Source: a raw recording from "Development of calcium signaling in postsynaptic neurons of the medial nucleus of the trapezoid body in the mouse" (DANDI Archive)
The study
The authors image calcium in neurons of the medial nucleus of the trapezoid body (MNTB), an auditory brainstem relay driven by the calyx of Held, in slices from mice aged one day to three weeks (hearing onset is at about day 12). They give transmitter receptor agonists or trains of electrical stimuli.

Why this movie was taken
It is one of many recordings made to compare receptor-linked calcium signals across ages. Here DHPG, an agonist of group I metabotropic glutamate receptors, is applied to a slice from a female mouse at postnatal day 14; time and dose are not stored. Widefield fluorescence of GCaMP (brighter when calcium rises). Left: fluorescence, fixed contrast, not bleach-corrected. Right: dF/F against each pixel's first 40 s, smoothed, roughly corrected for bleaching (black -5.3%, dark grey no change, white +15.8%); background is not subtracted. The clip runs 0 to 595 s in 199 frames, about 3 s apart, pixels binned 3x3. No motion correction: paired light and dark edges on the right suggest tissue movement, slowly darkening cells may be bleaching, and bands or uniform shifts may be optical. Scale not recorded; individual cells are not labelled. The recording was not chosen for its content and may be uneventful.

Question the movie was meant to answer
Does calcium in MNTB neurons at this age change when DHPG is applied, and if so in which cells, when and for how long?

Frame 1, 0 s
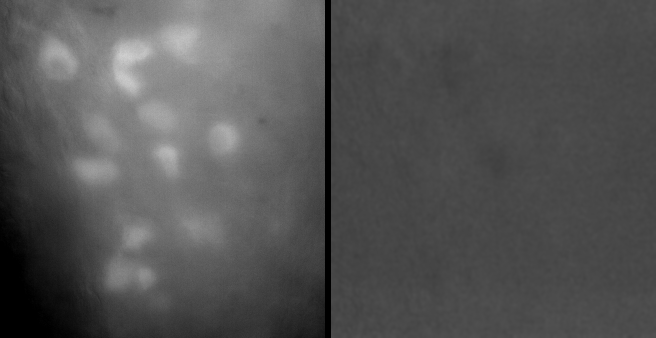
The labelled cells are principal neurons of the MNTB, each normally driven by one giant glutamatergic terminal, the calyx of Held, whose fast AMPA-receptor currents let the neuron follow sound-evoked firing and send precisely timed glycinergic inhibition to other auditory nuclei. DHPG bypasses the fast receptors. Group I mGluRs (mGluR1 and mGluR5) couple through Gq to phospholipase C, and the IP3 produced can release calcium from the endoplasmic reticulum; in other neurons they also open TRPC-type cation channels or depolarise the cell enough to admit calcium through voltage-gated channels. At day 14, two days or so past hearing onset, the question is how much of this pathway remains coupled to somatic calcium.

About a dozen compact GCaMP-filled somata stand out from hazy, out-of-focus tissue. The upper-left neuron has a bright rim around a dimmer centre, probably cytoplasm around a nucleus that excludes the sensor. Differences in brightness between cells could reflect sensor expression or depth as much as resting calcium. The dF/F is almost uniform, with only faint dips over a few neurons, including one near the centre, so no cell shows a calcium rise. The neurons appear to be at rest, though this frame belongs to its own baseline.

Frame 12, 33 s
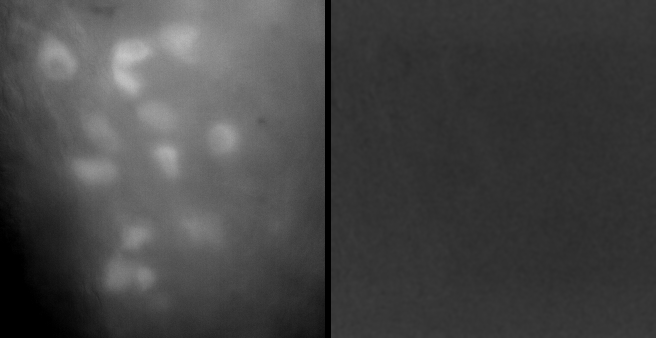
The MNTB neurons stay at rest: none shows a calcium rise that stands out from its surroundings, and the somata keep the same relative brightness. The small darkening by 33 s spreads across neurons and neuropil alike, after straight-edged bands crossed the field at 21 to 27 s. That pattern fits a change in illumination or readout rather than calcium leaving cells, which would follow their outlines.

The faint dips over a few neurons at the start are gone by about 12 s. Those cells began slightly below their own baseline average, perhaps from a tiny early calcium change or from sensor or focus settling, and the difference is too small to call a response.

Because this interval lies within the baseline period and the time of DHPG application is unknown, the quiet says nothing yet about mGluR coupling. It does suggest that these cells have no large spontaneous calcium transients at this sampling rate, though single spikes or brief events could be missed.

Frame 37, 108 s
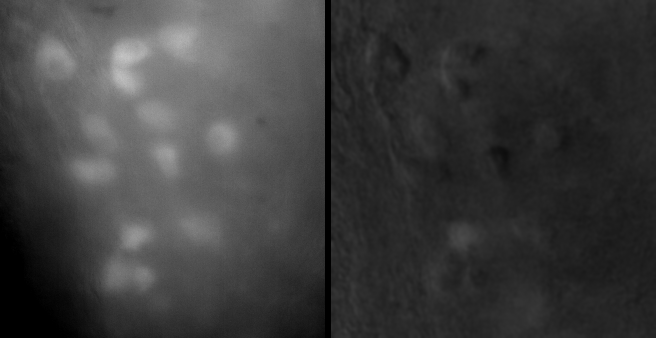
The MNTB neurons still show no clear calcium response; the slice is slowly shifting and probably changing focus. Several somata, including the upper-left neuron and the bright pair beside it, develop lighter left edges and darker right edges that deepen steadily from about 57 s. Fibre-like tissue at the left margin gains similar relief, as expected if cells and neuropil move leftward together.

One lower neuron, just above the bottom pair, is the exception to watch. From about 72 s its whole soma gradually stands out in dF/F, partly because its surroundings dim, and by 108 s it also looks more compact in the fluorescence. That could be a small, slow calcium rise, but the soma coming into focus explains it equally well. The central neuron darkens over the same period, which movement, defocus or bleaching could produce without a fall in calcium.

IP3-driven store release in other neurons often has a distinct onset; none is visible here. Without the DHPG timing, this argues neither for nor against mGluR coupling.

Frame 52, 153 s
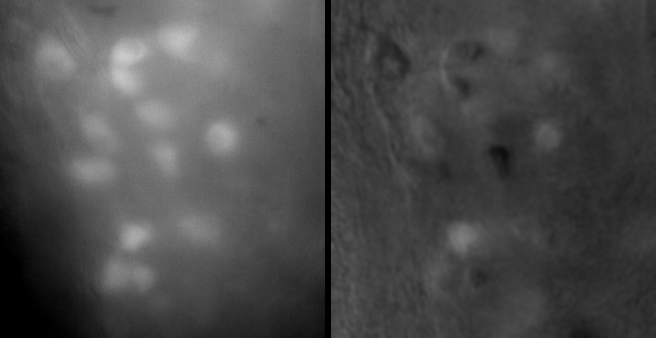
The tissue as a whole begins to brighten, the first change shared by all the MNTB neurons. The haze between somata, which comes largely from sensor in out-of-focus cells and processes, drifts down until about 138 s, turns upward at roughly 140 to 150 s and has gained about 2% of baseline by 153 s. Every labelled neuron turns with it; even the central one stops falling and starts back up, though it is still below baseline. A shared turn in cells and neuropil is what bath-applied DHPG might produce on arrival, but a change in illumination would also be shared, and the interval is too short to decide.

Two neurons are ahead of this turn. The rounded right-hand soma emerges in dF/F from about 123 s, fills by 138 s and stands about 2% above its surroundings at 153 s, without the strong paired edges of the upper-left cells. The lower neuron, climbing since about 72 s, stands nearly 4% above. Because both began before the shared turn, their early parts probably reflect focus drift or spontaneous calcium changes, unless agonist reached them first. Faint soma-sized patches also appear near the top neuron.

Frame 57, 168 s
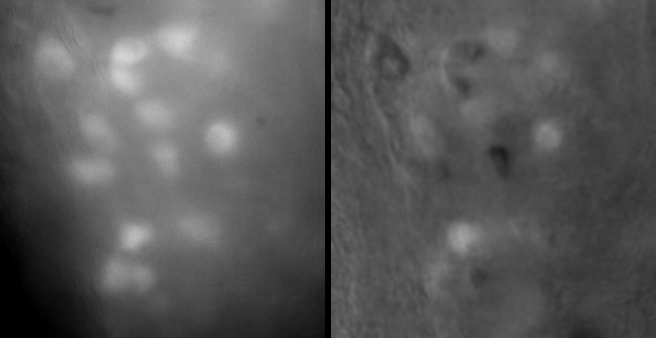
Calcium is probably rising across the labelled tissue, with extra gains in some neurons. From 153 to 168 s the haze between cells climbs steadily by about 1.7% of baseline, so out-of-focus neurons and processes seem to take part. The right-hand neuron gains about 3% across its whole rounded soma and pulls ahead of its surroundings; the lower and top neurons gain about 2.5%, and weaker soma-sized rises strengthen in the neuron above the central cell and the left-middle cell.

An illumination change would scale everything by similar fractions and cannot explain this extra somatic gain, although it could lift the field. Defocus cannot easily create light across the whole field, but it could alter single cells. The slice keeps creeping leftward, too slowly for the paired edges on the upper-left cells to change much, so displacement still needs allowing for.

A ramp this slow fits gradual agonist wash-in with IP3-linked release or calcium entry, a guess without the DHPG timing. The central neuron is carried upward with the field but by less than its surroundings, so it shows no added rise of its own.

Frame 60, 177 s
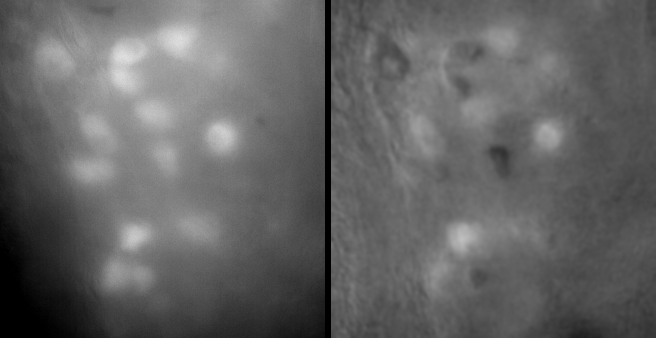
Calcium probably keeps rising throughout the labelled tissue, most strongly in a subset of MNTB neurons. The right-hand neuron gains most, about 3% in 9 s against about 1.3% for the field, with its clearest step between 174 and 177 s, and the rise fills the soma. The top neuron and the one above the central cell also become more distinct, with a smaller gain in the left-middle cell. The lower neuron is still among the brightest in dF/F, but its latest gain matches that of nearby tissue, so its own calcium may be approaching a plateau.

The shared climb lifts the central neuron back to about its baseline level. That need not mean its own calcium is rising, because its contrast with its surroundings still falls; out-of-focus light from active neighbours would lift it in this way.

Sustained rises of different size would suit uneven mGluR coupling or drug access, with continued IP3-driven release and calcium entry. Over so short a step the slow leftward creep of the slice is too small to see, so steady edges do not show that movement has stopped. Slow focus drift and the unknown DHPG timing leave the cause open.

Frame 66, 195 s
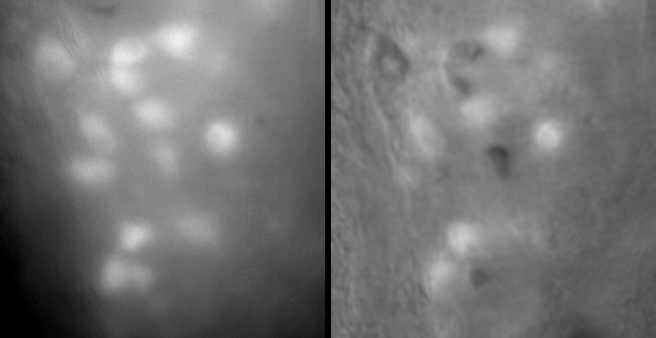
The calcium rise in the tissue is probably still building, and more MNTB neurons add to it. The field climbs by nearly 2% of baseline between 177 and 195 s. The top neuron and the one above the central cell gain clearly over nearby tissue, climbing gradually from about 183 s, and the left-middle cell gains less. The left member of the bottom pair becomes a new candidate, standing about 2% above its surroundings by 195 s. The right-hand neuron reaches its greatest lead, nearly 5%, at about 189 s, while the lower neuron's lead levels off, so the first cells to stand out may be near their own maxima.

No cell shows a sharp peak and decay, as a single burst of store release might produce. If DHPG is present, this fits sustained IP3 signalling with continued calcium entry; in cortical neurons store-operated entry maintains the DHPG response (PMC5735122). Whether MNTB neurons use it here is a guess.

The central neuron rises with the field but keeps losing contrast with its surroundings. The slow leftward creep continues and axial drift remains possible, so individual somatic leads are less secure than the shared climb.

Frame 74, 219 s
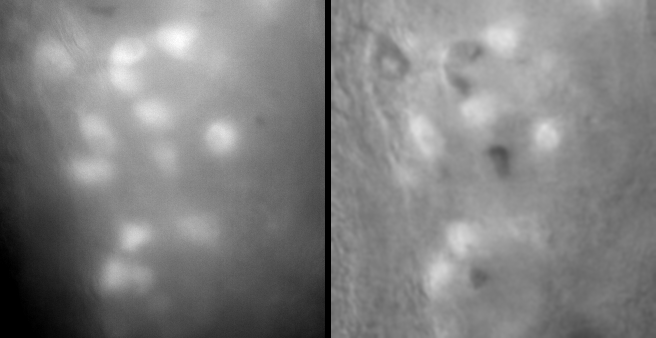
The tissue-wide calcium signal probably keeps growing, while individual neurons stop pulling ahead of it. The field gains almost another 2% of baseline by 219 s. The left-middle neuron still gains on its surroundings, most clearly from about 204 s and most strongly along its left side; the slice is creeping leftward, so displacement may supply part of that asymmetry.

The right-hand and lower neurons lose contrast because the haze around them rises faster than they do: their total fluorescence is still increasing slowly. Their own calcium may have reached a plateau or begun to slip, but no fall is visible outright. The top neuron and the one above the central cell stay ahead of their surroundings, as does the left member of the bottom pair. The whole-field dips at 198 and 207 s are too brief and uniform to be cellular events.

Elevations lasting tens of seconds suggest continued calcium supply, perhaps entry or store refilling and release, balanced by extrusion; whether DHPG drives this is unknown. The central neuron is now above its baseline level, but only because the surrounding light has risen; it gains less than the field.

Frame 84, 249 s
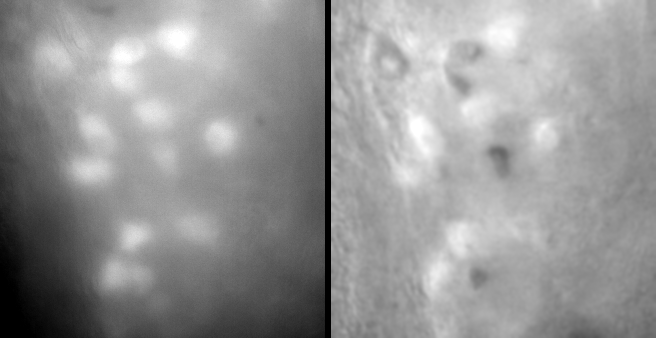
The tissue-wide calcium signal probably approaches its height, while the earlier responders keep losing their lead. The field climbs from about 6% to nearly 9% above baseline, including a small quick step near 249 s that is probably optical. From about 225 s the right-hand neuron and the one above the central cell become less distinct. Their total fluorescence does not fall; the haze rises faster. After local background is allowed for, the right-hand soma's own light has dropped, so extrusion and store reuptake may be outpacing calcium supply there, perhaps as mGluR signalling desensitises, but defocus would look the same and its outline is softening.

The left-middle neuron remains the most raised, strongest toward its upper-left side. The neuron just below it brightens along its left side from about 234 s. That cell has a faint dark right flank, so continuing leftward movement may contribute to both, and it is only a tentative candidate.

The lower neuron and the left member of the bottom pair stay raised but lose some contrast. The central neuron gains light with the field and still lags it. A shared climb in all these cells could be an agonist effect; the differences between them are harder to assign.

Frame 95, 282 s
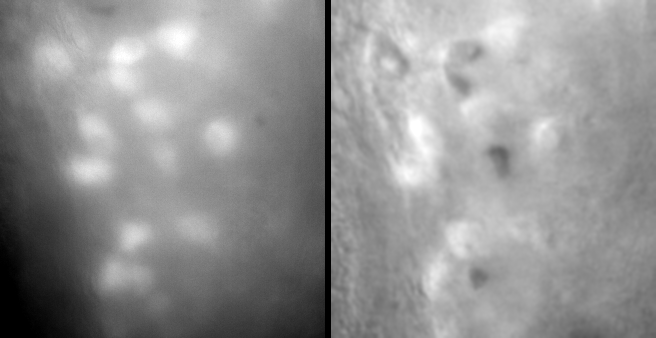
The tissue-wide signal peaks at about 252 s, nearly 9% above baseline and about 11% above its level just before the climb, and then begins a slight fall. The change from climb to plateau is shared by cells and neuropil, as if calcium supply and removal had come into balance across the tissue, or the light driving the climb had steadied.

The neuron just below the left-middle cell is the exception. Its dF/F keeps climbing from about 255 s and spreads from its left side across much of the soma by 282 s; its raw fluorescence also strengthens while its surroundings slip. The dark right flank noted at 249 s fills in rather than deepening, which displacement alone would not do, though the slice is still creeping leftward and its clearer outline leaves a focus change possible.

The left-middle neuron stays high without further gain. The top neuron, the one above the central cell and the right-hand neuron all fade slowly, faster than the tissue around them, as if extrusion and store reuptake now exceed supply; drift through focus could mimic this. Opposite trends in different cells cannot come from a uniform illumination change, but tilting of the slice could produce them. The central neuron stays darker than its surroundings.

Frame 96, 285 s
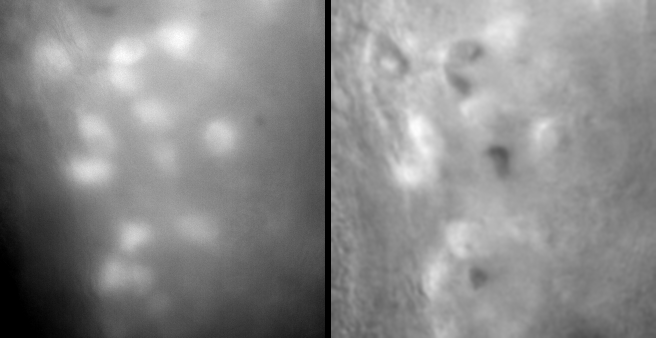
No new calcium event appears over these 3 s. The left-middle neuron and the one below it remain the most strongly raised, and the lower neuron and the left member of the bottom pair still stand out. Cells and surrounding tissue dim together by about 1% of baseline, which fits a small illumination or readout change better than simultaneous calcium clearance. The central neuron's slight extra darkness falls within that shared dimming.

The right-hand neuron's remaining signal is now concentrated along its upper-left side, with the rest of the soma close to its surroundings and a faint dark patch beside its right flank. Its earlier rise filled the soma, so calcium has probably fallen, but this residual crescent may owe more to slight displacement or defocus than to calcium confined to one side of the cell.

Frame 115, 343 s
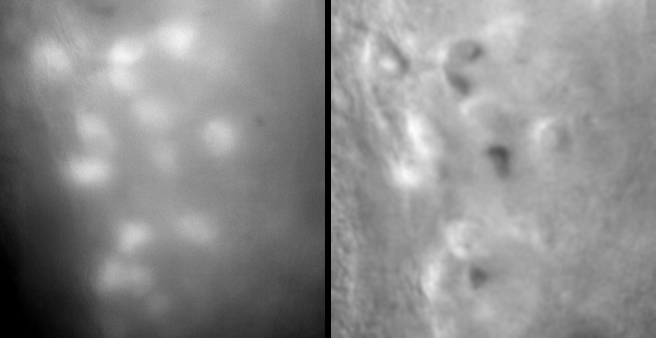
The tissue holds its raised signal: the haze between cells stays 7 to 8% above baseline throughout, so whatever lifted it is sustained over this minute. Prolonged agonist action with calcium entry could do this; a lasting change in light could too.

Over the same period the individual neurons lose their lead, and leftward tissue movement increasingly shapes what remains. The right-hand neuron, whose whole soma rose earlier, now has a light left edge and a dark right flank that deepens gradually from about 304 s, and its raw image sits slightly further left. The neuron above the central cell keeps only a thin upper-left rim, and the lower neuron's signal also becomes more rim-like. Extrusion and store reuptake could explain the loss from the cell bodies, but the residual crescents are not good evidence for local calcium.

The left-middle neuron and the one below it remain the most raised, though their lead fades and narrows leftward as both shift left. A faint soma beneath the bottom pair stands out slightly more by 343 s, a weak candidate that focus could explain. The central neuron stays darker than its surroundings. No second shared onset appears.

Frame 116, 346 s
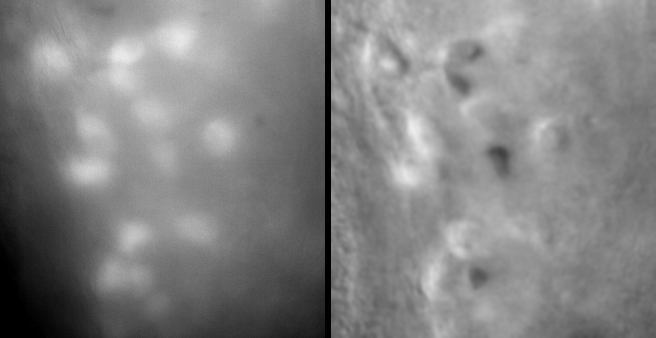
No neuron starts or ends a calcium event in these 3 s. Cells and the tissue between them dim together by a little over 1% of baseline, and the somata keep nearly the same contrast against their surroundings. Calcium clearance would follow individual cells at their own rates, so a small change in illumination or readout is the likelier cause. The central neuron's extra darkness falls within that shared dimming and need not mean its calcium has dropped.

The left-middle neuron and the one below it remain the most raised, so whatever sustains their signal has not stopped abruptly. The right-hand neuron keeps its light upper-left edge and dark right flank; the slice's slow creep would not show over so short a step. With no sudden change in any cell, this interval adds nothing for or against mGluR coupling.

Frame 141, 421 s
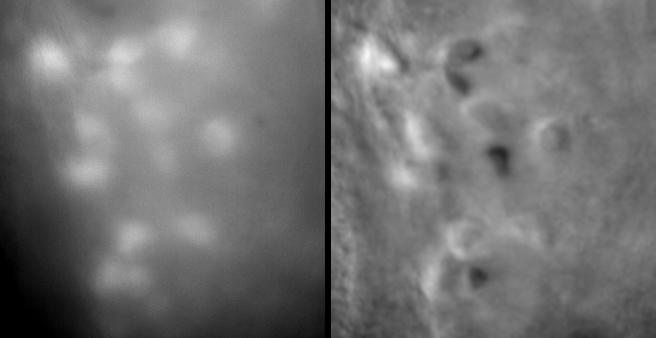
Calcium is possibly rising late in the upper-left neuron, while the tissue as a whole starts to recover. The haze, level until now, falls gradually from about 6.5% to below 5% above baseline by 421 s, partly in small steps that look optical. Against that fall the upper-left neuron climbs from about 350 s, clearly faster than before, and by 406 to 421 s stands some 4% above its surroundings when its leftward shift is allowed for. The signal fills most of the left part of the soma, and the raw soma brightens against dimming tissue, so sideways movement alone explains it poorly. Its image is a filled blob with no dim nucleus, unlike its early rim, so the cell is being viewed at another depth and a focus change remains a serious alternative.

The left-middle neuron and the one below it lose signal and narrow leftward, with a clearer dark right flank on the lower cell; declining calcium and continued displacement probably both contribute. The right-hand neuron is now mostly a rim. The field-wide dimming also deepens the central neuron's darkness.

A late, slow rise in one cell, out of step with the shared signal, could reflect uneven mGluR coupling but is weak evidence for it.

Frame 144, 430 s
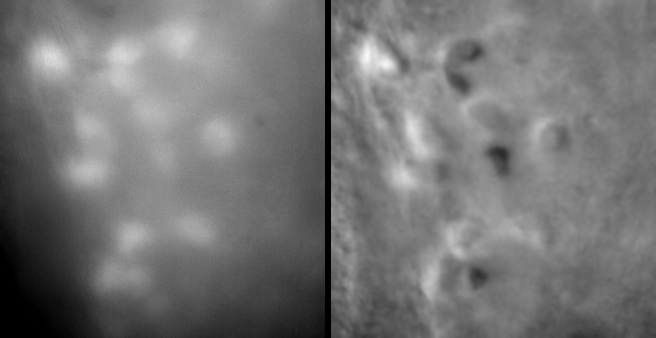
No MNTB neuron visibly starts or ends a calcium event over these 9 s. The upper-left neuron stays raised across most of its soma, neither climbing further nor decaying, so its late, slow rise has at least not collapsed. If calcium is the cause, supply and extrusion are roughly balanced over this interval; a soma that came into focus and stayed there would look the same.

The left-middle neuron and the one below it keep their narrowed, left-sided signal. The right-hand neuron and the one above the central cell remain light upper-left rims around bodies at or below the level of the surrounding tissue, so neither soma shows a remaining elevation of its own. These reliefs look fixed because the slice's slow creep is too small to see in 9 s. The central neuron stays dark without deepening noticeably. Small field-wide flicker affects cells and neuropil together and says nothing about mGluR signalling.

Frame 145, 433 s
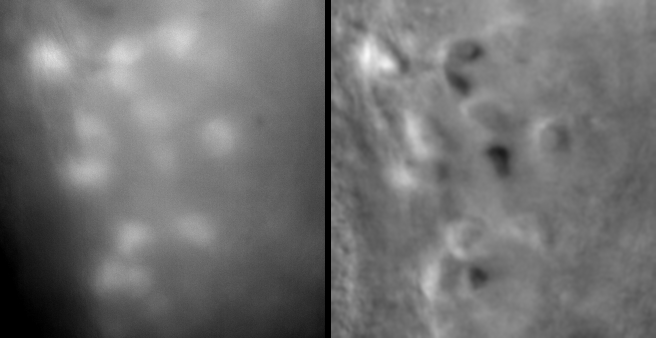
No MNTB neuron visibly starts or ends a calcium event in these 3 s. Somata and the tissue between them dim slightly together, while each cell keeps nearly the same contrast with its surroundings. Pumps and store reuptake would be unlikely to lower calcium by a similar amount in every cell and in the neuropil at once, so a small drop in illumination or readout is the likelier cause. The central neuron's extra darkness falls within that shared change.

The upper-left neuron remains raised across most of its soma, so its late signal is sustained rather than a brief transient, though a soma held in better focus would look the same. The left member of the bottom pair is now mainly a left-sided crescent, as is the rim of the lower neuron, so displacement may account for much of what remains there. Nothing here bears on when DHPG arrived.

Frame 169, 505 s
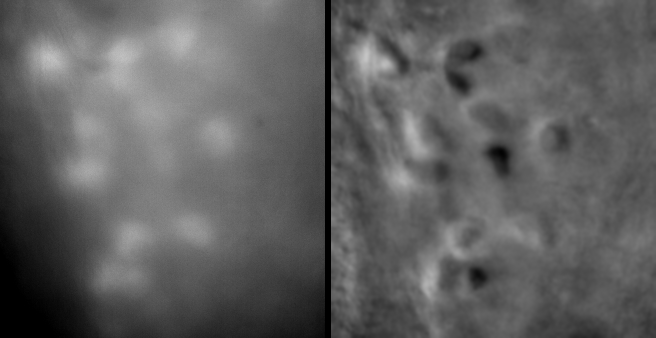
The tissue-wide signal continues to subside, and the late signal in the upper-left neuron fades with it. Cells and neuropil lose about 2% of baseline between 433 and 505 s. Uncorrected fluorescence falls somewhat faster than it did early on, before the shared climb; bleaching alone usually slows with time, so calcium returning toward rest across the tissue is probably part of this, with bleaching and illumination contributing.

The upper-left neuron loses its lead from about 450 s and its signal retreats toward the left side of the soma, while the raw cell dims and loses definition. Extrusion and store reuptake may be returning its calcium toward rest, but several other somata also look softer, so defocus could produce the same loss.

The left-middle neuron and the one below it keep narrowing to left-sided strips as their right flanks darken. The left member of the bottom pair also darkens inside its crescent, so no whole-cell elevation remains there. The right-hand neuron, the one above the central cell and the pair beside the upper-left neuron darken within their bodies relative to the field, and the central neuron deepens too, as drift out of focus would produce. No neuron starts a new rise.

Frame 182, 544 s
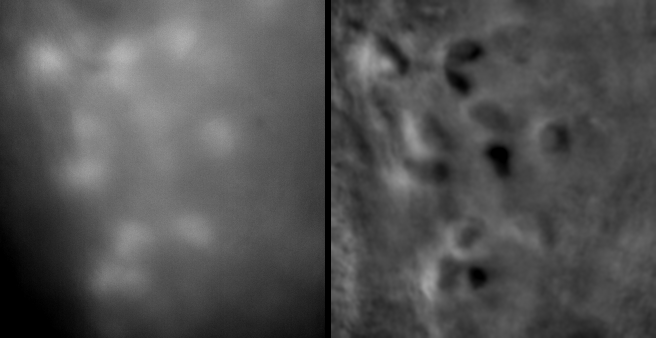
No MNTB neuron starts a calcium rise in these 39 s, and the signals that remain are subsiding without any abrupt step. Somata and neuropil dim together, gradually and with small flicker, and a little faster than in the preceding minute. The tissue is now only about 1% above baseline, so the shared elevation is nearly over on this scale; recovery of calcium, bleaching and falling illumination cannot be separated.

The upper-left neuron keeps its left-weighted signal but falls faster than its surroundings, at about the same pace as since 457 s, and no second rise follows. The left-middle neuron and the one below it remain left-sided strips with dark right flanks, and the left side of the slice is still creeping leftward.

The central neuron's darkest area widens modestly, and the soma above it also darkens. Cells rich in sensor could bleach by a larger fraction than diluted, hazy neuropil, or drift out of focus, so neither needs falling calcium. Any further mGluR-driven response this late would have to be too small to separate from this drift.

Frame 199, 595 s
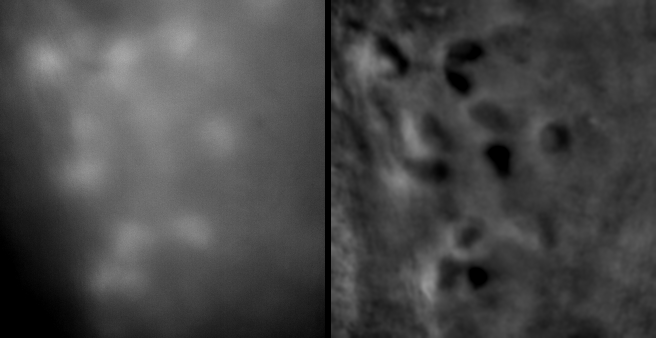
No MNTB neuron starts a calcium rise before the recording ends, and the remaining signals keep sinking smoothly. Somata and neuropil dim together, while each cell keeps its pattern. The left-middle neuron and the one below it remain displaced left-sided strips, and the upper-left neuron fades without a second rise. The pair beside it and the central neuron darken further, as bleaching, defocus or falling illumination would produce without a fall in calcium; the central cell is at the display's lower limit. The field ends near baseline, but the bleaching correction sets it there, so full recovery of calcium cannot be read from it.

Across the movie the main event is shared: cells and neuropil turn upward together at about 140 to 150 s, climb about 11% by 252 s, stay high to about 340 s and decline slowly. That is probably a tissue-wide calcium rise and the best candidate for the DHPG response. Several somata rise beyond their surroundings during the climb, led by the right-hand neuron, but these smaller differences are mixed with drift. Without the DHPG timing or a vehicle control, the cause stays probable rather than shown.

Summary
MNTB principal neurons relay calyx of Held input. Group I mGluRs can add a slower signal: Gq and phospholipase C make IP3, which can release stored calcium, and entry may follow; in cortical neurons store-operated entry sustains the DHPG response (PMC5735122). Pumps and store reuptake then restore rest.

The tissue was quiet at first, apart from the lower neuron (from about 72 s) and the right-hand neuron (from 123 s) slowly standing out. At about 140 to 150 s all cells and the haze between them turned upward together. The field climbed about 11% by 252 s, stayed high to about 340 s and then declined. On top of this, the lower and right-hand neurons led most at 180 to 190 s, by nearly 5%; the top neuron, the one above the central cell and the left bottom cell at about 207 s; the left-middle neuron and the one below it at 270 to 300 s; and the upper-left neuron at 410 to 440 s. The central neuron rose with the field but always less.

The slice crept leftward throughout, most on its left side, and probably moved through focus, so single-cell leads are less secure than the shared rise.

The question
Probably yes: calcium changes, mainly as a shared, slow rise in cells and neuropil from about 145 s, more than half-maximal for roughly four to five minutes. Defocus does not readily create such light, and an illumination change cannot explain extra somatic gains such as the right-hand neuron's. Another DHPG recording from the same mouse turns upward at about 145 s too, and recordings at postnatal days 7 and 14 do so at about 120 to 135 s and fall from about 305 to 310 s; this suggests a common application protocol. One further day-14 recording changed only about 1%, and one at day 21 showed no clear matching onset. Which cells respond directly is uncertain: the right-hand neuron is the best single candidate, while the central cell and the pair beside the upper-left cell show no added rise. The lower neuron's rise began before the shared onset, so it cannot simply be the drug. Without application times, a vehicle control or an antagonist, the link to DHPG is inferred.

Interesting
1. The neuropil haze carries most of the signal. Dendrites, out-of-focus neurons or other labelled cells may respond; optical effects of solution exchange are a less likely alternative. Confidence in the rise is high, in a calcium cause moderate. Optical sectioning, vehicle controls and group I antagonists would test it.

2. Cells peak broadly in order from the right and lower parts of the group to the leftmost neurons, where the tissue also moves most. Tilt through focus could explain the order as well as drug access. A calcium-insensitive reference dye would separate them.

3. The upper-left soma changes from a rim around a dim centre (0 s) to a filled, bright body (430 s). The focal plane probably left the nucleus; sensor entering the nucleus of a stressed cell is less likely. Z-stacks with a nuclear stain would tell.

